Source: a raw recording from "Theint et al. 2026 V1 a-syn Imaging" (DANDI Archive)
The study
Lewy body dementias involve alpha-synuclein aggregates in cortical neurons and impaired visual perception. The authors injected primary visual cortex (V1) of Thy1-jRGECO1a mice with alpha-synuclein pre-formed fibrils, which seed aggregates, or a control solution, and imaged the awake mice through a cranial window over the following months.

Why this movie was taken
It is one of many recordings of spontaneous or grating-evoked activity. Here the awake, head-fixed mouse faces a black screen, 3 months after injection; no visual stimulus is listed. The file does not say which injection it received. The field is in upper layers of V1. jRGECO1a is a red calcium indicator that brightens in neurons and their processes when they fire; it does not report aggregates. Left: fluorescence, fixed contrast. Right: same field, rise above each pixel's 30th percentile in this clip, black 0% to white +60%; faint flickering grain is photon noise. The clip is 59.6 s from the middle of a longer recording (10 raw frames/s, 4 averaged, so 0.4 s per frame). Pixels are 1.1 µm, each panel about 410 µm wide. Frames are rigidly aligned; motion in depth remains, bleaching is uncorrected. The clip was not chosen for its content and may be uneventful.

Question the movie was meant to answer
What spontaneous activity do V1 neurons and their processes show without a visual stimulus, for comparison between fibril-injected and control mice?

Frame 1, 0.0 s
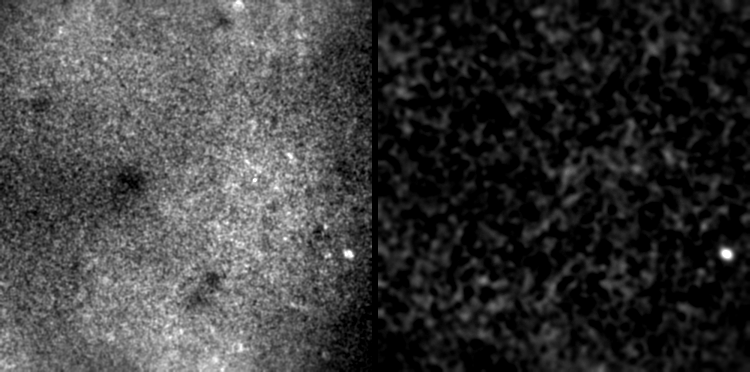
This is upper-layer V1 of an awake mouse, where Thy1-driven jRGECO1a fills excitatory neurons, mostly pyramidal cells. When such a cell spikes, voltage-gated channels admit calcium and the sensor brightens within tens of milliseconds. In Thy1-jRGECO1a lines the signal then halves in roughly 110-180 ms (PMC6181368, anesthetized mice), so a brief burst can rise and largely fade within one or two 0.4 s frames. Most of the haze here is neuropil, the mesh of dendrites and axons too fine to resolve, and the dark gaps in it are probably blood vessels, which carry no sensor. With a black screen, activity must come from recurrent cortical circuits, thalamus and signals linked to arousal or movement. The experiment asks whether seeded alpha-synuclein alters that activity; the sensor cannot show aggregates, and this animal's injection is unknown.

At the start the network is quiet apart from one compact structure, about 10 µm across, whose fluorescence is roughly double its own low level in this clip. It is probably a small soma or a thick dendrite cut crosswise, caught during a calcium transient. The surrounding neuropil shows only weak, patchy elevation. A few faint elongated streaks near the middle may be dendrites with slightly raised calcium, but one frame cannot separate them from photon noise. Other bright puncta in the raw image barely exceed baseline; they may be resting processes or sensor trapped in lysosomes, which occurs in these mouse lines (PMC6181368).

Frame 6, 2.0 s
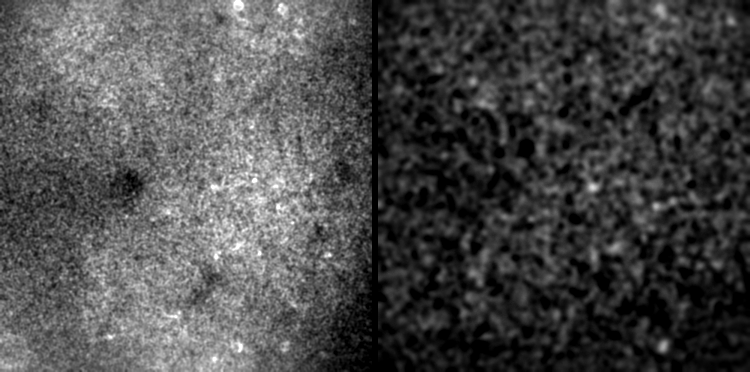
Small sources take turns while the neuropil gradually rises. The compact structure active at the start stays high through 0.8 s, about 90% above its baseline, then is back near baseline at 1.2 s. It probably kept spiking until then, because the sensor alone would have faded sooner; calcium clearance within one frame explains the abrupt end. Meanwhile a softer patch in the lower left rises at 0.4-0.8 s and fades, probably an out-of-focus soma or local neuropil. At 1.6 s another small structure on the right flashes for a single frame, consistent with a brief burst, and a small soma at the top edge is raised at 1.6-2.0 s.

By 2.0 s the neuropil is raised over much of the field, about 8% above baseline and most in the upper half, suggesting many dendrites and axons took up calcium together, perhaps with a change in arousal or a movement; neither was recorded here. The steady puncta, somata and vessel-like gaps keep their sharpness during the rise, so no loss of focus is detectable, although a small shift within uniform neuropil would leave little trace.

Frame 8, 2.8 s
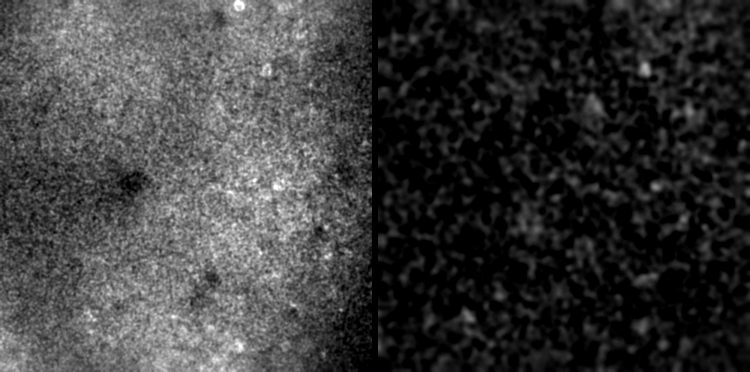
The neuropil falls back to its low level within 0.8 s, first in the lower half of the field and by 2.8 s almost everywhere, with the upper right last. Calcium clearance after a brief network event explains this: the fall spreads over two frames, slower than the sensor's own decay in Thy1-jRGECO1a mice, so the shared input probably tapered off over a few hundred milliseconds.

Against this quieter background, a compact source in the upper middle flares at 2.4 s. By 2.8 s only a dimmer, broader, roughly triangular patch remains near there, possibly the same cell's dendrites or a neighbouring process still holding calcium. At 2.8 s a small ring-shaped soma also brightens farther up and to the right, after a weak rise at 2.4 s. The dim centre fits a nucleus that excludes the sensor. With focus steady, a short burst is its likeliest cause.

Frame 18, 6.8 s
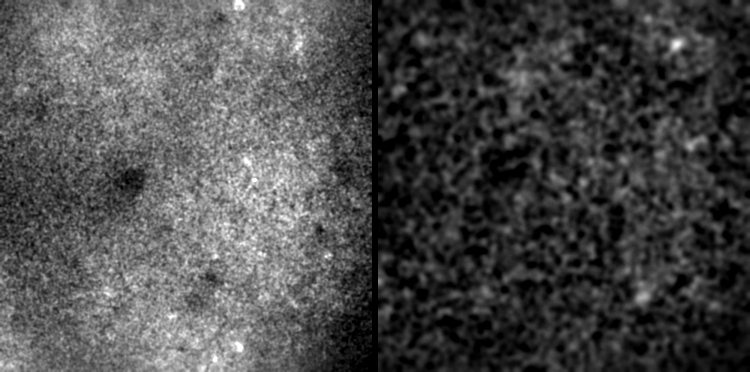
The neuropil fluctuates in waves of weak, shared elevation while individual sources flash on top. At 3.6 s several small sources and a hazy patch rise near the middle; by 4.0 s most of the sources have faded and the elevation is spread over the upper two thirds. At 4.8 s nearly the whole field is dim, about 6% below baseline, then the neuropil recovers by 5.6 s, ebbs at 6.0 s and rises again to about 8% above baseline at 6.8 s. Shared synaptic drive could produce this; the vessel-like gaps hold both position and contrast, so motion gives no clear alternative.

The ring-shaped soma seen at 2.8 s fades at 3.2 s and is gone by 3.6 s, which fits calcium clearance. One source on the right is high at 3.6 s, weaker at 4.0 s, and something at about the same place rises again at 6.0 s, perhaps repeated firing. At 6.8 s a compact structure in the upper right brightens sharply. It was already faintly visible in raw fluorescence, so a calcium transient is more likely than a new cell moving into the plane.

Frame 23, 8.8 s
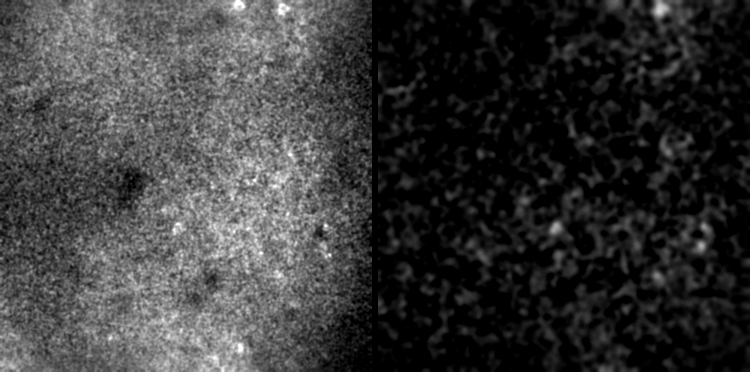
Individual neurons or processes take turns firing while the shared neuropil signal holds until about 8.0 s, then drains away. From 6.4 to 8.4 s it stays at least 5% above baseline, far longer than the sensor's decay, so shared drive probably continued. The upper-right source dims at 7.2 s and is lost by 7.6 s, consistent with the end of a short burst. At 7.6 s a compact structure left of centre flares; it is weaker at 8.0 s, lost at 8.4 s and modestly raised again at nearly the same spot at 8.8 s, perhaps a second burst. Other sources flash for one frame, in the upper middle at 8.0 s and on the right at 8.4 s. A thin streak at 7.6 s may be a dendrite.

From 8.4 to 8.8 s the neuropil drops over most of the field, yet a small, roughly ring-shaped soma brightens at the top edge, where one was also raised at 1.6-2.0 s. It rises against the falling neuropil, and the neighbouring ring-like soma stays unchanged, so this is best read as independent firing by that cell.

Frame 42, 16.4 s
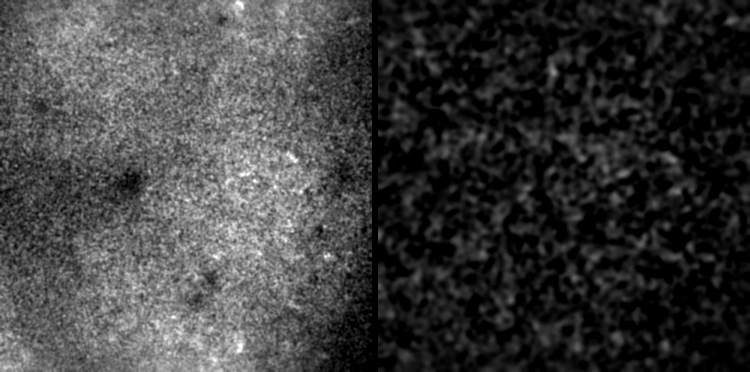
Spontaneous activity stays sparse, with different small sources active at different moments over a slowly fluctuating neuropil. The top-edge soma stays raised through 9.6 s, so it probably keeps spiking for about a second. A source just below the small right-hand gap is strongest at 9.2 s. Another compact structure, probably a small soma about 60 µm from the left-of-centre source, is raised at 9.6-10.0 s and lost by 10.4 s. In the lower-left corner a further source is active at 10.0-10.8 s, peaking at 10.4 s. Brief, uncoordinated bursts in separate neurons would give this pattern.

The neuropil is raised more broadly at 12.8 s and peaks at 13.2 s, about 6% above baseline. It drops in one frame to below baseline at 13.6 s and reaches a low at 14.0 s, deepest across the right half. By 15.2 s it has partly recovered, with a few small sources on the right; it rises again at 16.0 s, and by 16.4 s a weak, diffuse elevation remains. Shared synaptic input rising and falling could explain this, with the lopsided drop reflecting input that differs across the field.

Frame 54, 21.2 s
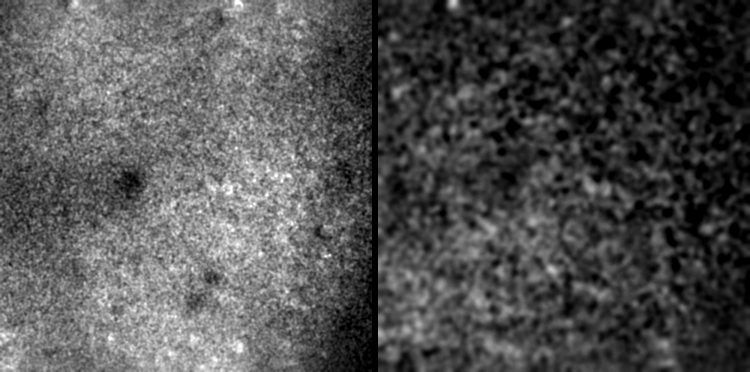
The network passes through its quietest moment of this interval, then the neuropil lights up broadly within a single frame. At 18.0 s a compact source in the upper left, probably a small soma or thick dendrite, flares and is gone by 18.8 s, when nearly all the neuropil is at its low level. A different source near the bottom edge is strong at that moment, weak or absent at 19.6 s and raised again at the same spot at 20.4-20.8 s, consistent with two bursts that do not depend on the shared signal.

Between 20.8 and 21.2 s the neuropil jumps to about 11% above baseline. The rise reaches about 20% in the lower left and only about 6% in the upper right, and a compact source appears at the top edge. Synchronized input, perhaps arousal-related, could cause this. The uneven spread argues against a simple change in illumination, and the steady structures keep their sharpness, so a focus shift is not needed to explain it.

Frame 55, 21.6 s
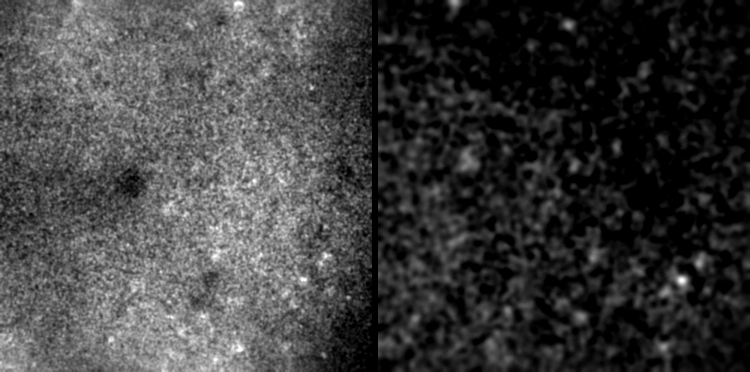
The neuropil rise collapses almost as fast as it came: within one 0.4 s frame the shared signal falls from about 11% to 2% above baseline, and only a weak remnant persists in the left and lower parts, where it had been strongest. Calcium clearance after a brief synchronized input can account for this drop, because jRGECO1a in Thy1 lines loses half its signal in roughly 110-180 ms (PMC6181368). The event therefore probably reflects input lasting well under a second.

Against that fall, a compact source in the lower right flares, with a weaker neighbour about 25 µm away. It is probably a small soma or thick dendrite in a calcium transient of its own. The top-edge source persists almost undimmed, so it is probably still firing while the shared input has stopped. A soft patch just above and left of the large gap may be an out-of-focus soma.

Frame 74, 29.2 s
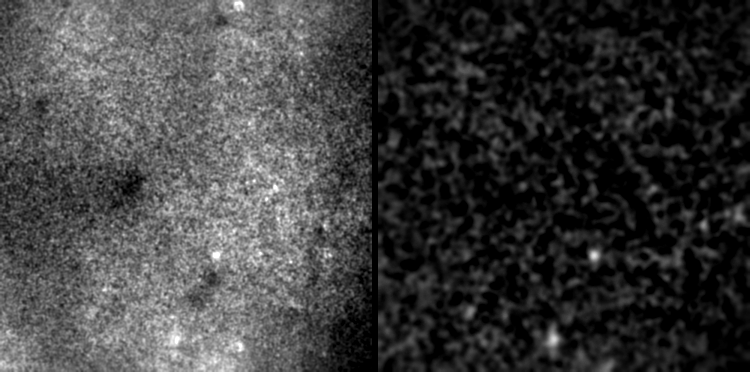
The strongest local transient of this interval opens it: a source at the bottom edge more than doubles its fluorescence at 22.0 s, stays high at 22.4 s and is near baseline by 22.8 s, with a weaker source about 75 µm along the edge at 22.0 s. Meanwhile the neuropil builds a second broad rise, to about 9% above baseline at 22.8 s, when a compact source in the upper left flares and weaker ones appear near the centre and on the right. The neuropil is still raised at 23.2 s, then drops below baseline in one frame at 23.6 s. Such a drop fits shared input that stops abruptly, given the sensor's fast decay in these mice.

The neuropil then fluctuates, with brief rises at 25.2 and 28.8 s and lows at 24.8 and 26.4 s, while scattered neurons or thick dendrites take turns: one beside the top-edge soma at 26.8 s, then a close pair on the right, about 20 µm apart, at 28.0 s. A source near the bottom is raised at 28.0 s, absent at 28.4 s and stronger at 29.2 s, consistent with two bursts. The lower-middle source now active had also risen at 9.6 and 16.8 s, so one neuron is probably firing repeatedly.

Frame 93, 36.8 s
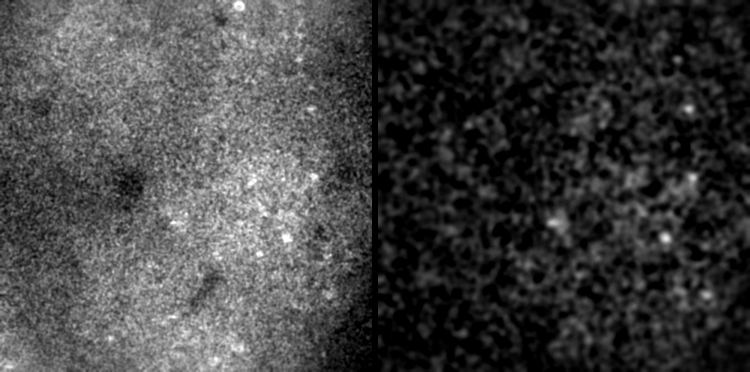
Spontaneous activity continues as scattered bursts over neuropil that swings between brief lows and rises. The two lower sources are lost by 30.4 s, and at 31.6 s most of the neuropil is low while one compact source in the lower-left corner stands out, staying raised to 32.4 s. At 32.4-33.2 s a spot at the edge of the small right-hand gap brightens; it was raised at 28.0 and 29.2 s, so one neuron or process may be firing repeatedly. The neuropil rises at 33.2 s, mainly in the upper half, drops in one frame and partly recovers by 34.4 s, when a strong upper-left source and a weaker one about 50 µm away are raised together; both are gone by 35.6 s.

A further rise at 35.2 s, with the lower-middle source active again and the small top-edge soma raised, gives way to one of the deepest lows of the clip at 36.0 s, about 8% below baseline. By 36.8 s the neuropil is raised around the centre and right, along with several compact sources and a broader, irregular one left of centre, where a source also rose at 7.6 s. Shared recurrent or arousal-related drive could recruit them together.

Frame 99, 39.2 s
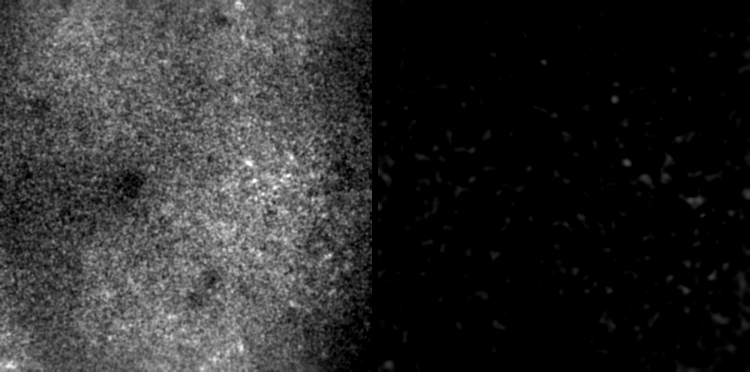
Neurons fire in brief, staggered bursts over a fluctuating neuropil, then almost everything falls quiet together. The sources at 36.8 s are mostly lost by 37.2 s. At 37.6 s two others flare near the centre. At 38.0 s one appears in the lower left, the right-hand source that led the clip is raised again, and a second ring-shaped soma at the top edge, faint at 37.6 s, brightens; it is gone by 38.4 s.

From near the position of the brighter central source, a faint streak extends at 38.0 s to a spot about 35 µm away, and that spot flares at 38.4 s. This may be one oblique dendrite with different parts active, though separate processes could look similar; the spot is the lower-middle source already active several times earlier, including at 35.2 s.

At 38.4 s the neuropil is raised and two other compact sources also peak. They dim at 38.8 s and nearly vanish by 39.2 s, as calcium clearance would predict. The neuropil is then at its deepest low so far, about 10% below baseline, suggesting that ongoing shared input briefly lapsed.

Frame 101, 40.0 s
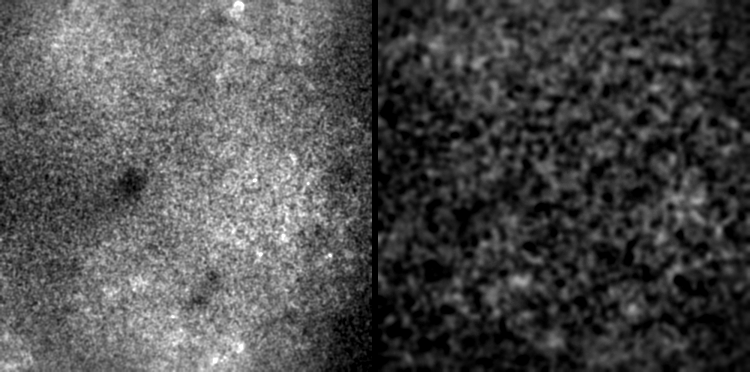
The neuropil rebounds from its low within 0.8 s, patchily at 39.6 s and across nearly the whole field by 40.0 s, going from about 10% below baseline to 9% above it, with no compact source standing far above it. Shared input reaching many fine dendrites and axons at once could raise calcium this way while few somata in the plane fire strongly. The rise is somewhat stronger in the upper half, and patches right of centre and in the lower middle stand out, where local activity may be greater.

The vessel-like gaps and steady structures keep their contrast as the signal climbs, so no change of focus is detectable. Synchronized input is therefore the simpler reading, although a depth shift of a few micrometres through uniform neuropil cannot be fully excluded without a calcium-independent marker.

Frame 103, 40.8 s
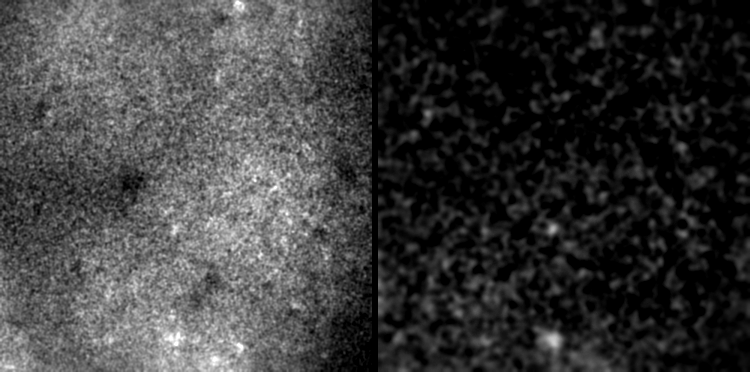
The shared neuropil signal drains away over 0.8 s while two local sources rise against it. At 40.4 s the elevation has weakened only slightly, mainly on the left, and lingers right of centre, where a small pair of sources is briefly raised. By 40.8 s the upper half is near its low level and only a weak remnant persists lower down. The signal stays up for two frames and then drops within one, so shared input probably continued until about 40.4 s, after which calcium cleared.

A compact source near the bottom edge flares at 40.8 s, after being faintly raised at the same spot at 40.0 and 40.4 s. That build-up while the neuropil falls favours local firing, probably in a small soma or thick dendrite; the same spot was active at 28.0 and 29.2 s. A weaker, smaller source appears near the centre in the same frame.

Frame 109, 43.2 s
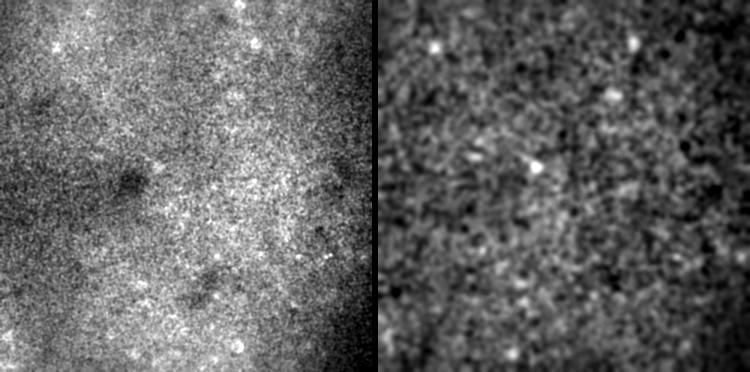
The network falls into a deep lull, then the neuropil recruits in two steps. By 41.2 s the bottom-edge source is gone and nearly all the neuropil is at its low level, where much of it stays until 42.4 s. One upper-middle source fires against this quiet: it is raised to a similar degree in three successive frames from 42.0 to 42.8 s, longer than one burst would last with this sensor, so it probably keeps spiking. A neighbour about 20 µm away joins at 42.8 s and outlasts it at 43.2 s.

At 42.8 s the neuropil rises to about 8-9% above baseline in the upper half while the lower half stays near baseline, so input reaches one part of the field first. By 43.2 s the rise spans the whole field at about 19%, the largest shared event so far, with new compact sources in the upper left, upper right and beside the large gap. The last has a short thin extension, perhaps a soma or dendrite with a branch. Strong shared synaptic drive could recruit these cells along with the neuropil; the steady structures stay sharp.

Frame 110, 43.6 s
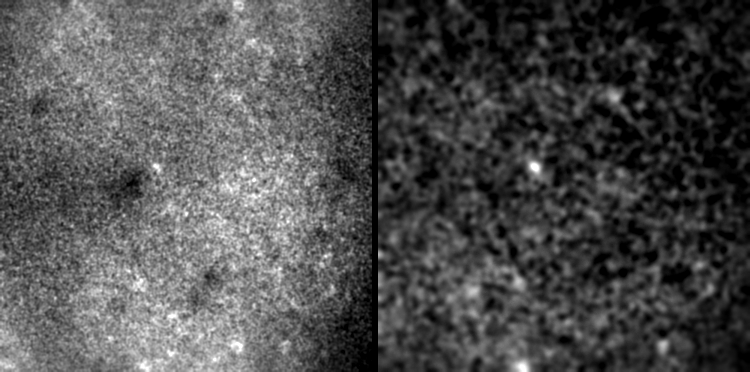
The shared neuropil signal halves within one frame, from about 19% to 10% above baseline, most in the upper and right parts and least in the lower left, while a few local sources hold or rise against it. The source beside the large gap stays as strong as before, so it is probably still spiking, but its thin extension is lost. The compact sources in the upper left and upper right vanish, while the one in the upper middle keeps its local excess over the fading neuropil. A faint streak of roughly 50 µm now runs obliquely from that source. It may be a dendrite of the same cell, though a single noisy frame cannot establish this.

A strong source appears at the bottom edge and a weaker one in the lower right, where neurons or thick dendrites may be starting separate bursts. Calcium clearance is fast enough to explain the neuropil drop in these mice, and a residue of 10% suggests that some shared input continues.

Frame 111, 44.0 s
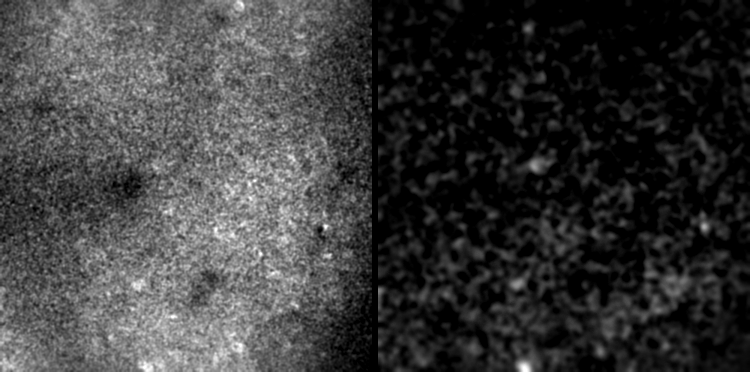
The shared neuropil signal keeps draining, down to its low level across the upper half, with a weak remnant in the lower part. Continued calcium clearance fits this second step. The source beside the large gap loses half of its signal and looks broader after two strong frames, as expected for a neuron or dendrite whose burst has ended. The bottom-edge source stays strong, about 58% above its baseline, so it is probably still firing independently of the neuropil; without new spikes this sensor would have faded by now.

The upper-middle source and its oblique streak are gone, so the dendrite reading gains no support. The lower-right source is lost too. A spot at the edge of the small right-hand gap brightens where one rose at 32.4-33.2 s, so the same neuron or process is possibly firing again.

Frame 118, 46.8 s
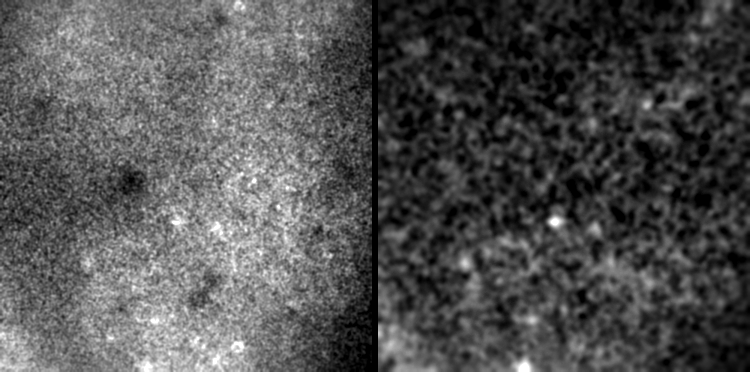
One neuron or thick dendrite at the bottom edge keeps signalling for over two seconds while the neuropil sinks into a deep lull and then recovers. At 44.4 s nearly all the neuropil is at its low level and the bottom-edge source drops to less than half, but it is back at 44.8 s and stays strong through 46.8 s, about 60-80% above its baseline. Sustained or repeated firing probably holds its calcium up. The one-frame dip is long enough for this sensor to fade, so a pause in firing of a few hundred milliseconds would explain it. The spot at the edge of the small right-hand gap also stays raised to 45.2 s.

The neuropil returns from 45.6 s, first mainly in the lower left, and by 46.8 s is raised broadly, to about 15% in the lower left and half of that in the upper half. A compact source below the centre flares in that frame, absent at 46.4 s, with a weaker one about 45 µm away. Its position matches the source seen at 7.6 and 36.8 s, so one neuron is probably firing again. Shared drive could recruit these cells together. A ring-shaped soma near the bottom is distinct yet barely above baseline, so it is probably not firing strongly.

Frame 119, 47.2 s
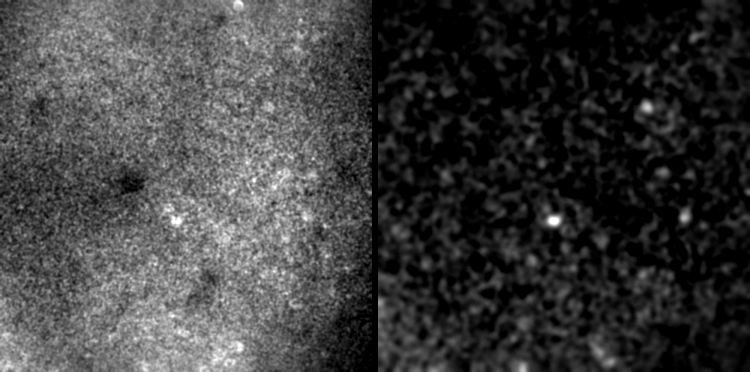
The shared neuropil signal collapses within one frame, leaving only a weak remnant in the lower part, while the source below the centre stays at least as strong, about 70% above its baseline. That persistence as its surroundings dim favours a real calcium transient from continued spiking in a small soma or thick dendrite. Its weaker neighbour fades, and the bottom-edge source, active for over two seconds, drops sharply, consistent with the end of its burst.

A source in the upper right, faintly raised at 46.8 s, is stronger now. Another flashes on the right for one frame, roughly 20 µm from the spot at the gap that was active at 44.0-45.2 s, so it is probably a different neuron or process. The neuropil drop fits the sensor's fast decay once shared input stops, and these new transients against it show local firing continuing on its own schedule.

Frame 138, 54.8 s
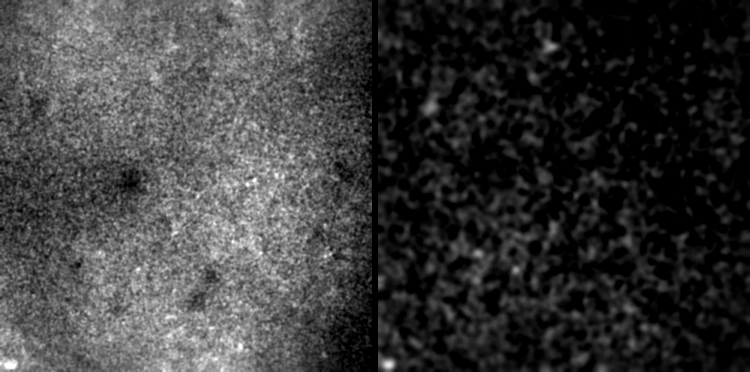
Separate neurons or thick dendrites fire briefly while the neuropil falls into a lull, rises twice and falls again. The source below the centre weakens at 47.6 s, when another flashes on the right, and is gone by 48.4 s, when one in the lower left is active. By 49.6 s these are lost and almost all the neuropil is low; it bottoms out at 50.4 s, about 7% below baseline.

At 51.2 s the neuropil is raised across the field, with two compact sources flanking the lower gaps and one at the right edge. The shared signal dips at 52.0 s, just as the source below the small right-hand gap, active at 9.2 and 28.0 s, flares for one frame. It rises again at 52.4-52.8 s, so this is a second brief wave rather than one sustained elevation, and falls by 53.2 s. A top-edge source near the upper-left corner, seen at 21.2 s, flares at 52.8 s.

At 54.4-54.8 s a strong source in the lower-left corner, where one rose at 31.6 s, suggests the same neuron firing again. The larger top-edge soma is dimmer than usual at 54.8 s, which probably means it is at rest.

